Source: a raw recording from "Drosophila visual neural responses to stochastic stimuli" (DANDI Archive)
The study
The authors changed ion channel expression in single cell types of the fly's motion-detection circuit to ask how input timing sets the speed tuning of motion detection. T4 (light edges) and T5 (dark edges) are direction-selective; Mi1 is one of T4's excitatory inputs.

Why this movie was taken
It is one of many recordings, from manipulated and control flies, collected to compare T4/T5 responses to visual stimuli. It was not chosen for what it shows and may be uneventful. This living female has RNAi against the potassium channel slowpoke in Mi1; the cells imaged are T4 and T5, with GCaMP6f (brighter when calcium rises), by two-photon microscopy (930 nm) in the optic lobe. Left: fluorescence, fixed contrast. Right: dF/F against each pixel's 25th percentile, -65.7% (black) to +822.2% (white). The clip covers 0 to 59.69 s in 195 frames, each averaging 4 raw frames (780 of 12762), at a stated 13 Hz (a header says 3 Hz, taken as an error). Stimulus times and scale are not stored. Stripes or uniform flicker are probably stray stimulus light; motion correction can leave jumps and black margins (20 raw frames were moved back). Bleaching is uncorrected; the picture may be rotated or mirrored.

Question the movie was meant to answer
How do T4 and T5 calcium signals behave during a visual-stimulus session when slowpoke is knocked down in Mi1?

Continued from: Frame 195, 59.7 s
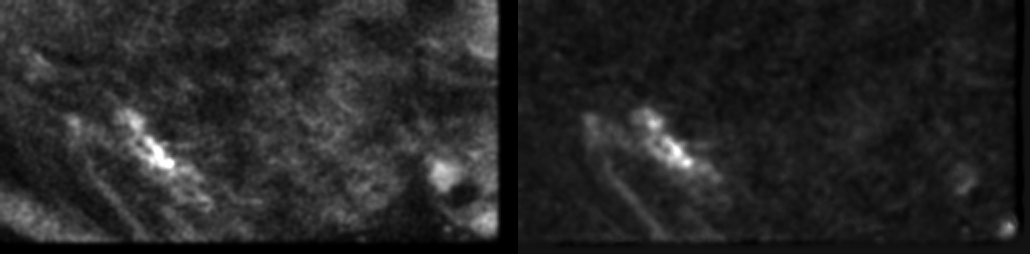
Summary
T4 and T5 compare inputs from neighbouring points in space to detect moving light and dark edges, respectively, and Mi1 supplies T4 with a fast excitatory input. Excitation admits calcium, which brightens GCaMP6f.

Here the T4/T5 processes spent most of the minute near resting calcium (0–9 s, and for example 16.9 and 40.0 s). Five waves of activity interrupted this quiet, beginning near 10.5, 22.5, 32.6, 44.6 and 58 s. Each of the first four crossed the imaged neuropil in about 3–3.5 s along two roughly parallel bands; the fifth was still under way at the end. The first two ran from the near edge to the far side, the third and fourth ran back, and the fifth started at the near edge again. At any one point on the first band, the first wave's signal stayed above half its peak for only about 0.6–0.9 s, so each wave is a relay of brief local responses. The fifth repeated the first in the same processes, 48 s later. Tissue jumps at 11.7–12.9 s and 22.5–23.1 s alter fine detail but not the direction of travel.

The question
The movie answers it partly. In this slowpoke-knockdown fly, calcium in T4/T5 processes rises in ordered waves and returns to rest between them (quiet at 0.0, 16.9 and 40.0 s; active at 12.3 and 59.7 s). The order, the reversal and the 48 s repeat fit edges swept back and forth across a retinotopic map. Three other flies from the dataset, one with the same knockdown and two driver controls, show sweeps that reverse at the same times, so the timing comes from the stimulus and not from slowpoke loss. Background light rises with the first, third and fifth waves and falls with the second and fourth, so these were probably light edges (T4) and dark edges (T5), respectively. If so, T4 still responds strongly without normal slowpoke in Mi1.

The movie does not show what slowpoke loss in Mi1 does. T4 and T5 are assigned only by inference, and direction and speed tuning are unmeasured. That needs stimulus times, assigned layers and many control flies at several speeds.

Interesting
1. Opposite sweeps use different processes. Maps of the first and fifth waves agree well in the part of the neuropil both cover, but overlap weakly with the third and fourth (10.8–13.5 and 59.1–59.7 s against 32.6–34.8 and 44.6–47.7 s). This fits direction-selective subtypes ending in different lobula plate layers (PMC5582866). Confidence is moderate, because the plane also shifts. Repeated sweeps in known directions, with layers identified, would test it.

2. Thin neurites brighten beside active swellings at 11.7 and 59.7 s but are inconspicuous at 16.9 and 40.0 s. Calcium may rise in axons as well as terminals. Confidence is fairly high that the signal is real, since it recurs at the same place, and low on identity. Sparse labelling and volumetric imaging would help.

3. The rounded patch at the border stays visible during quiet periods and roughly doubles in brightness over the minute, as does the structure below the dark gap, while the resting central neuropil hardly changes. (The very bright structure of the first 17 s leaves the field.) Slow drift of the plane or a slow calcium rise could explain this. Confidence is fairly high that they do not follow the waves, low on the cause. A calcium-insensitive red marker would help decide.

